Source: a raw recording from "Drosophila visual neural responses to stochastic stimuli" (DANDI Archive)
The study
The authors image neurons of the motion-detection circuit in the optic lobe of living fruit flies viewing visual stimuli. They alter ion channel expression in single cell types to ask how the timing of inputs to the direction-selective T4 and T5 cells relates to the speed tuning of motion detection.

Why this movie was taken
It is one recording of many, collected to measure the activity of individual cell types in control and manipulated flies; it was not chosen for what it shows and may be uneventful. This female fly has RNAi against a nicotinic acetylcholine receptor in Mi1, a medulla neuron that excites T4. One panel shows two-photon fluorescence of GCaMP6f in Mi1 (brighter when calcium rises). The clip is an excerpt of 59.69 s, 195 frames, each averaging 4 raw frames (about 0.31 s at the stated 13 Hz; the file's series header says 3 Hz, taken to be an error), so faster changes are blurred. Contrast is fixed; frames are lightly smoothed and appear already motion-corrected, which can leave black margins and jumps. Bleaching is uncorrected. Scale, orientation and the stimulus shown are not recorded. Horizontal stripes or uniform flicker are probably stray stimulus light.

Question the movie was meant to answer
Does the Mi1 calcium signal change over time in this fly during a visual stimulus session, and if so where and how?

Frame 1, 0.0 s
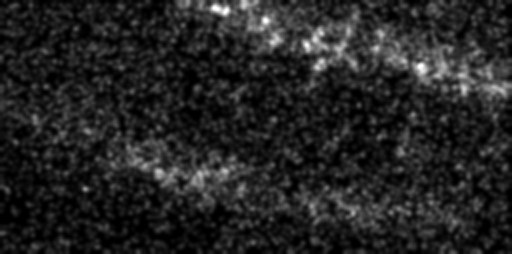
Mi1 neurons repeat once per column across the medulla, each sending one neurite down through the layers with arbors at set depths. In other work, Mi1 belongs to the ON pathway: L1 releases less glutamate when light increases, which relieves inhibition through a glutamate-gated chloride channel. Mi1 depolarizes, calcium rises, and it releases acetylcholine onto T4 dendrites in layer M10. Mi1 also receives cholinergic input, for example from L5, and the RNAi here should weaken part of that excitation, perhaps changing the size or timing of Mi1's responses. GCaMP6f reports the resulting calcium, although the averaging hides fast differences.

At the start, the reporter is concentrated in two roughly parallel bands, each probably one layer of arbors from many neighbouring columns. The stronger band is beaded and contains a few bright swellings, probably terminals or dendritic varicosities; the other is dimmer and more diffuse. Faint material between them could be connecting neurites, but it barely rises above noise. Which band is M9–10 cannot be told without orientation. Calcium looks low to moderate, yet brightness also depends on indicator amount, arbor density and focal depth, so this frame alone cannot separate rest from a visual response. It serves as the baseline.

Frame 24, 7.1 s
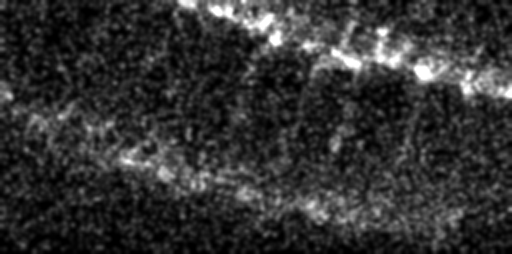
Mi1 neurons across many columns go through a shared fall and then a rise in calcium, probably because the visual stimulus begins to flicker. The GCaMP6f signal sags in both arbor layers until about 3.7–4.6 s, then climbs from 4.9 s and is well above the start by 7.1 s. Stray light in the dark parts of the field is steady at first and becomes irregular from about 3.4 s, so Mi1's rise follows within 1.5 s.

Stray light cannot itself be the rise: it lifts dark neuropil only slightly while the varicosities gain several times more. Between the first frame and 7.1 s the net signal grows about 1.6-fold in the beaded layer and 1.8-fold in the dimmer one, so both arbor levels share the change. Thin processes crossing between the layers now stand out, as expected if they are Mi1 neurites filling with calcium.

Light increases that disinhibit Mi1 through L1 could drive this. Clear activity despite the RNAi suggests that Mi1 keeps other drive, but one fly without a control cannot show how much was lost.

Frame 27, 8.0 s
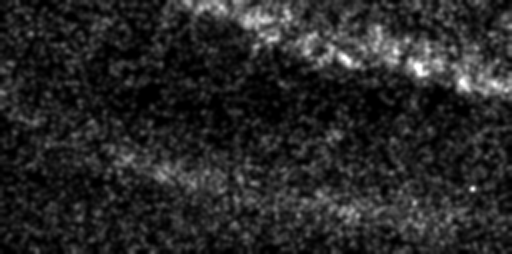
Mi1 arbors hold their raised calcium until 7.7 s, then the GCaMP6f signal drops in both layers within a single averaged frame, by about a third in the beaded layer after allowing for background and slightly more in the dimmer one. The crossing neurites almost disappear, but the varicosities remain clear.

The stray light falls at the same moment, from its highest level so far. That points to a real light decrease: L1 would release more glutamate, the chloride channels would open, calcium entry would slow, and acetylcholine release onto T4 would fall.

The drop is fast but possible. GCaMP-type sensors lose calcium at roughly 1–5 per second at 20 °C (PMC5138832), so a partial loss within 0.3 s is at the quick end of the range. The bead pattern keeps its arrangement, and its graininess is about what the dimmer light level predicts, so movement through focus is not needed to explain the change.

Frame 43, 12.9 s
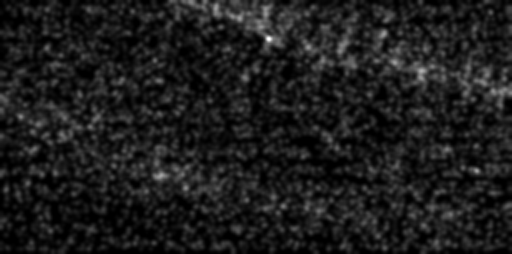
Mi1 neurons partly regain their bright state at 8.9 s, then lose calcium over about 4 s, probably because the flickering stimulus has ended. The irregular stray light gives way to a steady level at about 8.7 s, and the GCaMP6f signal fades in both layers to roughly a third of its 8.9 s level by 12.9 s, when the dimmer layer is almost lost.

The fall outlasts GCaMP6f's own decay, so excitation probably wanes gradually under steady light. In other work Mi1 also shows a transient calcium rise that decreases to a lower plateau during constant light (PMC13211874). Less calcium should mean less acetylcholine released onto T4.

The varicosities do not fade together. One prominent varicosity stays bright until about 11.1 s, apart from a single-frame dip at 10.2 s, and has halved by 11.7 s, while a neighbour loses half its brightness between 8.9 and 9.5 s. From 8.9 to 9.8 s the bead pattern changes more than brightness alone explains, so movement through focus probably contributes there.

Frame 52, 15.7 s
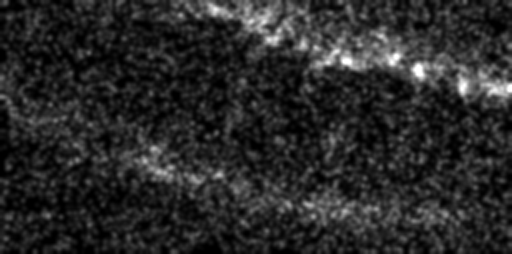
Mi1 neurons enter a second shared calcium rise as the flickering stimulus probably returns. The stray light turns irregular again at about 13.4 s, roughly 10 s after it first did so. The glow along both arbor layers at 13.8 s is partly that light, but by 14.8 s discrete varicosities stand out. The signal then eases at 15.1–15.4 s and is strongest in the beaded layer at 15.7 s, while the neuropil between the layers stays dark.

A second rise following a second bout of flicker suggests that Mi1 is being driven visually. Light increases relieving L1's inhibition would do this and raise acetylcholine release onto T4.

The varicosities sit closer together than the crossing neurites do, so each column probably contributes more than one swelling, as expected for a branched arbor. Their arrangement matches that of the first bright phase, so the same arbors are being sampled; the sag at 15.1–15.4 s shows no change of pattern that would betray movement.

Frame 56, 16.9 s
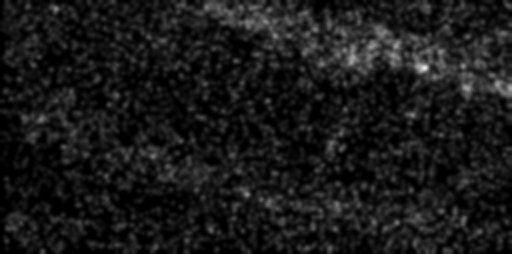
Mi1 neurons probably lose calcium soon after the 15.7 s peak because the flickering stimulus passes through a dark spell. The GCaMP6f signal falls by about a third by 16.0–16.3 s, hardly changes at 16.6 s, and by 16.9 s is half its peak in the beaded layer and almost gone in the dimmer one. The stray light follows the same course: it sinks, recovers slightly at 16.6 s, and at 16.9 s is well below its steady level.

A shared loss of drive over about a second fits this. With less light, L1 would release more glutamate onto Mi1, calcium would be cleared, and less acetylcholine would reach T4. The prominent varicosity stays in nearly the same place while it shrinks, which favours calcium over displacement.

At 16.0 and 16.6 s the bead pattern departs somewhat from the familiar one, so slight movement may add to those frames. At 16.9 s it does not, and the dimming there is the clearest.

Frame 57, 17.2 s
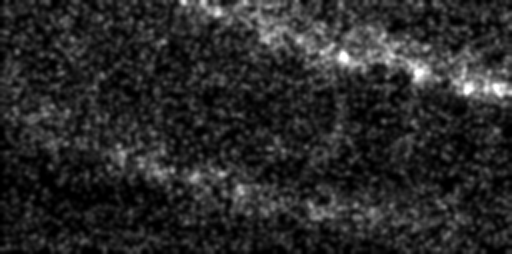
Mi1 neurons regain a bright GCaMP6f signal in both arbor layers within one averaged frame; the net signal doubles in each. In the beaded layer several varicosities brighten together along the edge facing the other layer, and the dimmer layer re-emerges as a chain of faint clusters.

The stray light jumps at the same time, from its lowest level of this bout to above its steady level. The increase in the arbors is several times larger than that jump and is concentrated in the varicosities, so most of it should be indicator fluorescence. The likely sequence is a light increase, less glutamate from L1, chloride channels closing on Mi1, calcium entry, and more acetylcholine released onto T4. Such a step down and up within 0.6 s suggests that Mi1 follows individual brightness changes in the stimulus, not only its slow average.

Some varicosities gain more than others, and the bead pattern matches slightly less well than brightness predicts, so a small movement may contribute.

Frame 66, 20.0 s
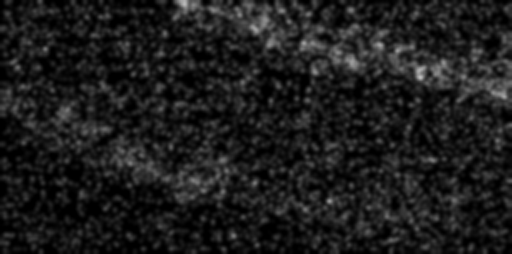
Mi1 neurons keep calcium fairly high but unsteady until 18.5 s, reach the peak of this bright phase at 18.8 s, and then lose most of the signal within about 1.2 s. At 18.5–18.8 s many varicosities are compact and bright, and thin neurites link the two arbor layers. By 19.1 s both layers have dropped by a third or more; two varicosities remain bright and have faded nearly in place by 19.7 s, and at 20.0 s both layers are low.

The irregular stray light becomes steady at about 18.5 s, so the last burst and the decline coincide with the probable end of the stimulus bout. A return from a dark spell to steady light could give Mi1 one final ON response through L1, after which excitation wanes, calcium is pumped out and acetylcholine release onto T4 falls. The first bright phase likewise ended with a burst at 8.9 s followed by decline.

The bead pattern is preserved through the peak and the fall, so focus is probably not the main cause. Two bouts about 10 s apart make a repeating stimulus likely.

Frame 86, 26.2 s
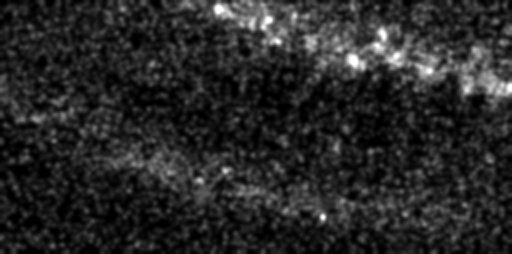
Mi1 neurons stay at low calcium for about 3.5 s under steady light, then enter a third shared rise when the flicker probably resumes. A modest brightening near 22.2–22.5 s, when the stray light is still steady, shows that Mi1 can also fluctuate without the flicker. The stray light turns irregular at about 23.4 s, and the glow that spreads into the neuropil at 23.7–24.0 s is mainly that light. Brightening in the arbors is stronger than in the neuropil, however, so Mi1 is probably already responding. The signal dips at 24.9–25.2 s, recovers at 25.5 s, and by 26.2 s many varicosities shine along the beaded layer.

Three neighbouring varicosities form nearly the same pattern at 20.9 and 26.2 s but are much brighter at the end, so the same arbors are sampled and calcium entry is the better explanation. The dimmer layer gains less in absolute terms, perhaps because it holds less indicator.

This third bout of flicker begins about 10 s after the second. Repeated light increases acting through L1 now look like the drive, with matching rises in acetylcholine release onto T4.

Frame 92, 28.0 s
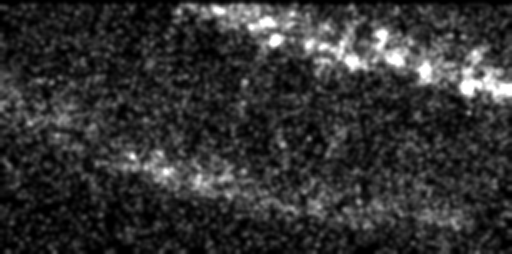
Mi1 neurons carry the third calcium rise further and hold it as a bright phase of about 2 s. GCaMP6f climbs in the beaded layer by 26.5–26.8 s, sags at 27.1–27.4 s, then recovers to its brightest at 28.0 s, the strongest frame so far. Several varicosities stay in nearly the same places throughout, which favours sustained calcium entry over a change of focus.

The swings follow the stimulus light. Stray light is highest at 26.8 s, so part of that peak is background, and it drops back at 27.1–27.4 s just as Mi1 sags; it is raised again at 27.7–28.0 s when Mi1 recovers. Light decreases and increases relayed through L1 would produce this order. The sag is uneven, with two varicosities staying bright at 27.1 s, so columns may see different parts of the pattern.

The dimmer layer brightens clearly by 28.0 s, and faint crossing neurites appear at 26.5 and 27.7 s. Excitation now reaches both arbor levels, and more acetylcholine should be released onto T4.

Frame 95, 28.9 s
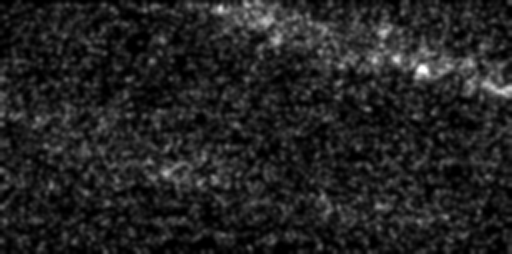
Mi1 neurons leave the bright phase abruptly, probably because the bout of flicker ends. GCaMP6f weakens at 28.3 s as the stray light falls and recovers at 28.6 s as it rises, so that first dip follows the light. By 28.9 s, when the stray light has settled to a steady level, both layers have dimmed within one averaged frame, losing nearly half of their net signal. The dimmer layer is almost lost, while one varicosity in the beaded layer stays bright in place as its neighbours fade.

If excitation fell as the stimulus stopped, calcium would be cleared and less acetylcholine released onto T4. A loss of half in about 0.3 s is near the fast limit for GCaMP6f at room temperature but possible. The bead pattern remains close to what brightness alone predicts, so an axial shift is not required.

The surviving varicosity was bright enough in the peak frames to exceed the display range, so it may have lost more than it appears to. It could also hold more calcium or indicator, or belong to a column that kept its drive.

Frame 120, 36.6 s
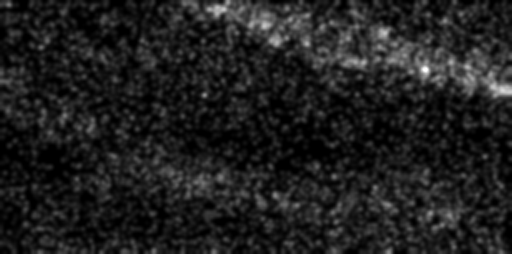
Mi1 neurons stay at low calcium for about 5 s, while the stray light is steady, and then recover only partly. The 28.9 s drop therefore was the real end of the third bright phase. GCaMP6f is low from 29.2 s to 33.8 s, with small upward fluctuations near 31.1 and 32.3 s and minima near 31.4 and 33.2 s, when the surviving varicosity has also dimmed.

The stray light becomes irregular at about 33.3 s, and Mi1 begins to regain signal within a second: clusters form in the beaded layer at 34.2–34.5 s and discrete varicosities are seen by 35.4 s. This is the fourth bout of flicker, again about 10 s after the last. The rise is modest and stalls at well under the level of the earlier bright phases through 36.6 s, and the dimmer layer changes little. The light may be mostly low here, so that L1 relieves Mi1 only briefly; adaptation or weakened cholinergic drive are other possibilities.

Averaged over the trough, the varicosities and crossing neurites lie where they did in the bright phase. Low calcium, not loss of the focal plane, probably explains the trough.

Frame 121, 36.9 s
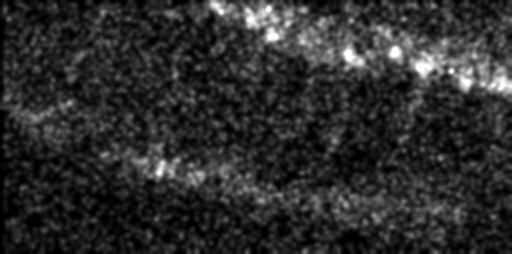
Mi1 neurons abruptly regain a bright GCaMP6f signal in both arbor layers, probably answering a light increase within the flicker. The net signal grows by more than half within one averaged frame, and the stray light steps up at the same moment. One varicosity in the beaded layer brightens and broadens almost in place, others emerge where little was visible, and the dimmer layer narrows into a crisper band with a new bright cluster. A faint neurite again descends from a bright varicosity toward the other layer, as in earlier bright phases.

Less glutamate from L1 would let Mi1 depolarize across many columns together, and acetylcholine release onto T4 would rise. The increase is several times larger than the stray light itself, so it is mostly calcium-dependent.

The response is uneven, since one varicosity hardly changes while its neighbours double. The tissue also shifts slightly in this frame, so movement may sharpen the jump. One frame cannot show that a sustained bright phase has begun.

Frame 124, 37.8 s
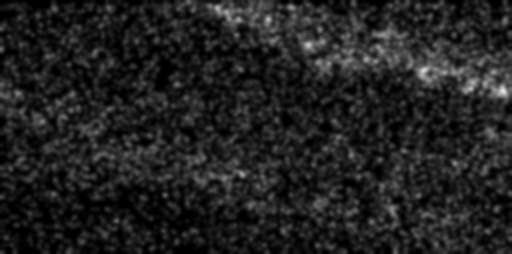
Mi1 neurons hold the bright state until 37.2 s, then lose GCaMP6f signal in both arbor layers over about 0.6 s. The varicosities of the beaded layer stay compact and bright at 37.2 s, shrink at 37.5 s and are weak by 37.8 s, when the dimmer layer has almost merged with background. Net signal in both layers is then about half its peak.

A two-step fall at this speed is within GCaMP6f's range, so Mi1 cells probably lost excitation together. Calcium clearance would then reduce acetylcholine release onto T4. The cause is less clear than in earlier dips: the stray light is still irregular but falls only slightly by 37.8 s. A light decrease in the part of the scene these columns view, or adaptation after the 36.9 s step, could explain the decline.

The bead pattern matches the familiar one as well as its brightness allows, so movement through focus does not seem to be the main cause. The ring-like profile at 37.8 s may be noise in a dim frame. Whether this ends the fourth rise or only interrupts it is undecided.

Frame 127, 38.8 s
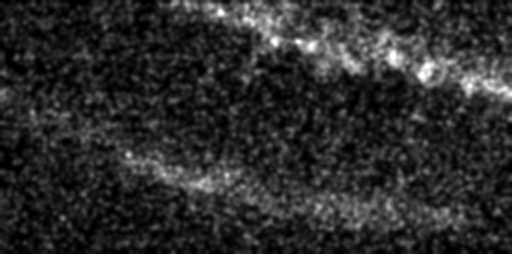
Mi1 neurons regain high calcium over about 0.9 s, so the 37.8 s drop was an interruption of the fourth bright phase rather than its end. GCaMP6f is still low at 38.2 s, climbs in both arbor layers at 38.5 s and rises further at 38.8 s. The dimmer layer changes most in character, from near background to a continuous band, and its net signal doubles as the beaded layer's does.

This burst comes just as the irregular stray light ends, near 38.6 s. Earlier bouts of flicker also finished with a bright burst, near 8.9, 18.8 and 28.6 s. The repetition suggests a response to the end of the bout, perhaps to a return to steady light, with L1 disinhibiting Mi1 and more acetylcholine reaching T4.

At 38.2 s the bead pattern is displaced more than its brightness explains, so brief movement probably affects that frame. By 38.5–38.8 s the pattern is the familiar one, which favours calcium entry into the same arbors.

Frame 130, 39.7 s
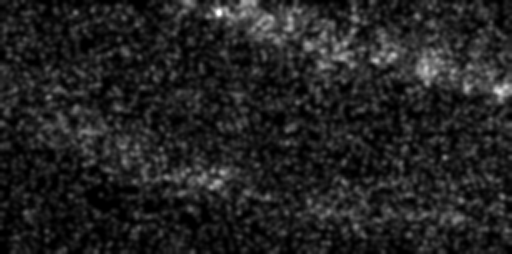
Mi1 neurons lose calcium again over about 0.9 s, as they did after each earlier bout of flicker. Most of the GCaMP6f loss comes by 39.1 s, when the dimmer layer breaks from a continuous band into faint patches and many varicosities weaken. One varicosity stays bright at 39.1 s, shrinks by 39.4 s and is only a diffuse glow by 39.7 s.

The stray light is now steady, so the likely reason is that the stimulus bout has ended and Mi1's drive through L1 is no longer renewed. The graded fall is within GCaMP6f's range and would fit clearance after excitation drops, with less acetylcholine then released onto T4.

The bead pattern is close to what falling brightness alone predicts, so the changing outlines of single varicosities may be noise as they dim. The fourth bright phase consisted of two short bursts, less sustained than the third, but its timing keeps the recurrence of about 10 s.

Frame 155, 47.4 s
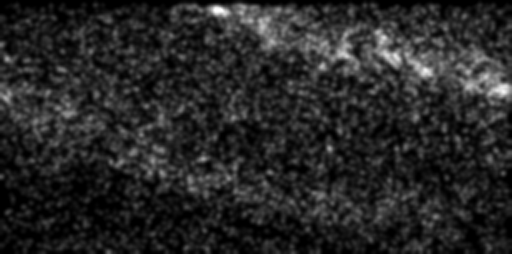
Mi1 neurons fall to low calcium under steady light, broken by brief recoveries, then begin a fifth rise when the flicker returns. GCaMP6f is already low at 40.0–40.6 s, so the brightening of both layers at 40.9 s is an isolated event after the fourth phase, not its continuation. By 42.2 s both layers nearly merge with background, as if Mi1 had lost excitation and cleared its calcium; a weaker flash follows at 42.5 s.

The stray light turns irregular near 43.5 s. At 44.0 s the beaded layer flashes and more than doubles its net signal, then collapses at 44.3–44.6 s as the light falls far below its steady level. This pairing suggests that Mi1 follows single bright and dark spells through L1.

From 44.9 s varicosities reappear close to their earlier positions. Both layers brighten clearly at 45.8 s, ease, and are bright again at 47.1–47.4 s, when acetylcholine release onto T4 should be raised. The dimmer layer more than doubles from its minimum, so it takes part fully.

Rises near 5, 14, 24, 34 and 44 s, each soon after flicker begins, make the repeated stimulus the likely cause.

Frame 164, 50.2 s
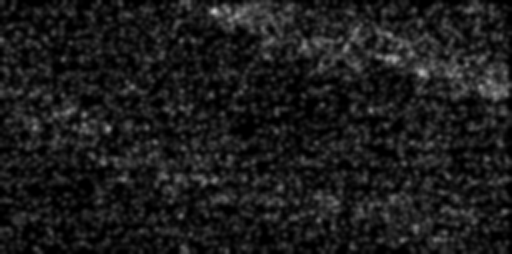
Mi1 neurons hold the fifth calcium rise, with one interruption, until a bright burst at 48.9 s, then lose calcium together over about 1.3 s. GCaMP6f dips at 48.0–48.3 s, when the varicosities are weak and diffuse, and the stray light is well below its steady level, so a dark spell relayed through L1 probably reduced Mi1's drive. Compact, bright varicosities return at 48.6 s and peak at 48.9 s.

The irregular stray light ends near 48.7 s, so a final burst and a decline again mark the end of a bout. One varicosity stays recognizable in almost the same place from 48.6 to 50.2 s: it peaks at 48.9 s and then loses about half its brightness, while the dimmer layer sinks to scattered patches. Waning excitation would allow calcium to be cleared and reduce acetylcholine release onto T4.

The fall is uneven, with another varicosity brightening again at 49.8 s. The burst near 49 s comes about 10 s after the one that ended the fourth bout, although 50.2 s alone cannot confirm a lasting trough.

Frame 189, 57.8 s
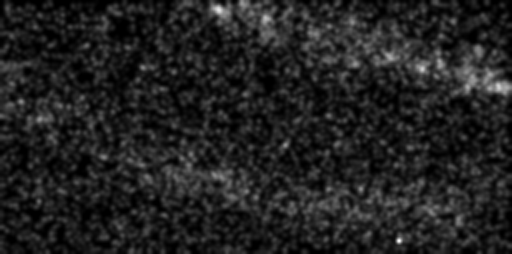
Mi1 neurons complete the trough that began near 49 s and then show only a weak sixth rise. GCaMP6f is lowest at 52.6–53.5 s under steady light, when both arbor layers nearly merge with background, after one brief flash at 51.1 s led by a single varicosity. The stray light turns irregular at about 53.6 s, and Mi1 rises within about 0.3 s, from 53.8 s. The haze over the neuropil at 54.2 s is mainly stray light.

The signal then fluctuates instead of climbing. It is highest at 54.8 and 56.3 s, falls almost to the trough at 56.9 s, when the light is again well below its steady level, and partly recovers by 57.8 s. Even the highest points reach only about half the net signal of earlier peaks, and the dimmer layer recovers only to a faint band.

Light increases acting through L1 probably still excite Mi1 and raise acetylcholine release onto T4, but less strongly. Baseline and peak are both lower than early in the recording, so bleaching, slow drift or adaptation may have accumulated.

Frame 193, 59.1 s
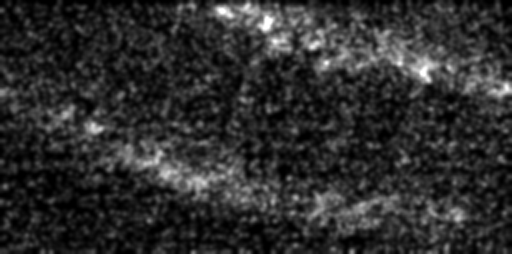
Mi1 neurons raise calcium across both arbor layers over about 0.6 s, in the strongest response for some 20 s. GCaMP6f is low at 58.5 s, when the stray light is well below its steady level, then climbs at 58.8 s and again at 59.1 s as the light recovers. Two varicosities in the beaded layer return almost where they were at 57.8 s but brighter, which favours calcium entry into the same arbors.

The dimmer layer changes most, from scattered patches to a nearly continuous band with a new bright cluster, and its net signal more than doubles. A faint crossing neurite reappears, while the neuropil between stays mostly dark.

The timing is telling. The irregular stray light ends near 58.6 s, and each earlier bout also finished with a burst of Mi1 activity, near 8.9, 18.8, 28.6, 38.8 and 48.9 s. A step from a dark spell to steadier, brighter light would relieve L1's inhibition, excite Mi1 and increase acetylcholine release onto T4. The low, smeared look at 58.5 s is about what a dim frame should give, so returning focus is not needed.

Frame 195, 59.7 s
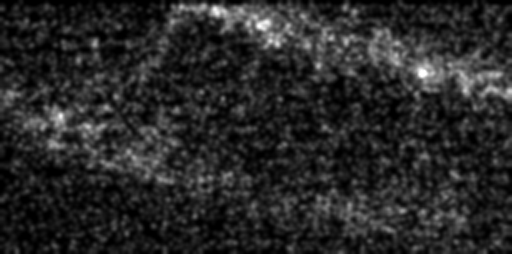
Mi1 neurons bring this last burst to a peak at 59.4 s, about 10.5 s after the burst that closed the fifth bout, and the excerpt ends as the signal falls. GCaMP6f brightens strongly in the beaded layer's varicosities at 59.4 s, with slight haze in the neuropil from stray light. By 59.7 s both layers have lost about a third of their net signal and the dimmer layer has broken into patches, while one varicosity stays compact and bright in place.

A loss of a third in 0.3 s is fast but within GCaMP6f's range, and it fits the decline seen after each earlier burst: excitation wanes, calcium is cleared, and less acetylcholine reaches T4. The faint process arching between the layers is a Mi1 neurite that also appears at this place in earlier bright phases, so it need not mean a new slice. The bead pattern differs slightly from the usual one at 59.4 s, so some movement is possible.

Overall, Mi1 calcium rises and falls across both layers about every 10 s, probably driven by bouts of flickering light. Without a matched control, the RNAi's effect cannot be judged.

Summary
Mi1 neurons, repeated once per column, carry ON signals through the medulla. In other work, light reduces glutamate release from L1, which disinhibits Mi1; calcium then enters and acetylcholine excites T4. Here GCaMP6f marks two Mi1 arbor layers, one beaded and bright, the other dimmer, joined by thin neurites. Neurites also continue beyond the beaded layer but not beyond the dimmer one, so these are probably M5 and M9–10. Both layers gained and lost calcium together, the beaded one about 3.4-fold and the dimmer one about 2.5-fold between low and high frames. Stray light in dark parts of the field shows six bouts of irregular flicker, starting near 3.4, 13.4, 23.4, 33.3, 43.5 and 53.6 s and lasting about 5 s, with steady light between. Mi1 usually rose within about 1.5 s of each start, peaked late, gave a bright burst as the bout ended (8.9, 18.8, 28.6, 38.8, 48.9 and 59.4 s) and then declined. Signal fell by about 30% from the first to the last quarter, which could be bleaching, drift or adaptation.

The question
Yes. Mi1 calcium changes throughout the clip, in both arbor layers, with a period of about 10 s that matches the stray light. Fast changes probably also follow the stimulus: of 34 large frame-to-frame jumps in the beaded layer, 29 went the same way as the stray light, though the arbors changed far more than the background, so the light did not simply add to the image. The dips at 8.0 and 16.9 s and the rises at 17.2 and 36.9 s are examples; the fall at 37.8 s is less clear. Averaged over bright and dim phases, the same varicosities and neurites lie in the same places, and single-frame bead patterns mostly look as brightness and noise predict. Movement is evident only briefly, most clearly at 8.9–9.8 s and also at 38.2 s. These are therefore probably visual responses in a fly with the receptor RNAi. The stray light is an indirect record of the stimulus, however, and the RNAi's effect cannot be judged from this fly. Two control flies and two other RNAi flies show stray light repeating at the same 10 s, and one of those RNAi flies has equally strong 10 s Mi1 swings; the others do not show them clearly, but settings and imaged regions differ.

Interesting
First, Mi1 fluoresced more strongly late in each bout than early, with a burst as the flicker ended. It could be an ON response to the return of steady light, or slow summation. I am fairly sure of the timing, less of the cause. Aligning many trials to the true stimulus and recording with the screen masked would test it.

Second, Mi1 also brightened briefly under steady light, as at 22.5, 40.9 and 51.1 s. These events could be spontaneous activity, changes of brain state or small movements; confidence is low. Recording in darkness with a calcium-insensitive red marker would separate them.

Third, one varicosity stayed bright as neighbours faded at 28.9 and 59.7 s. It is often the brightest in the field and exceeds the display range at peaks, which hides part of its fall, but it does dim in every trough. It could hold more calcium or indicator, or belong to a column with different drive. Ratiometric imaging with receptive-field mapping would help.

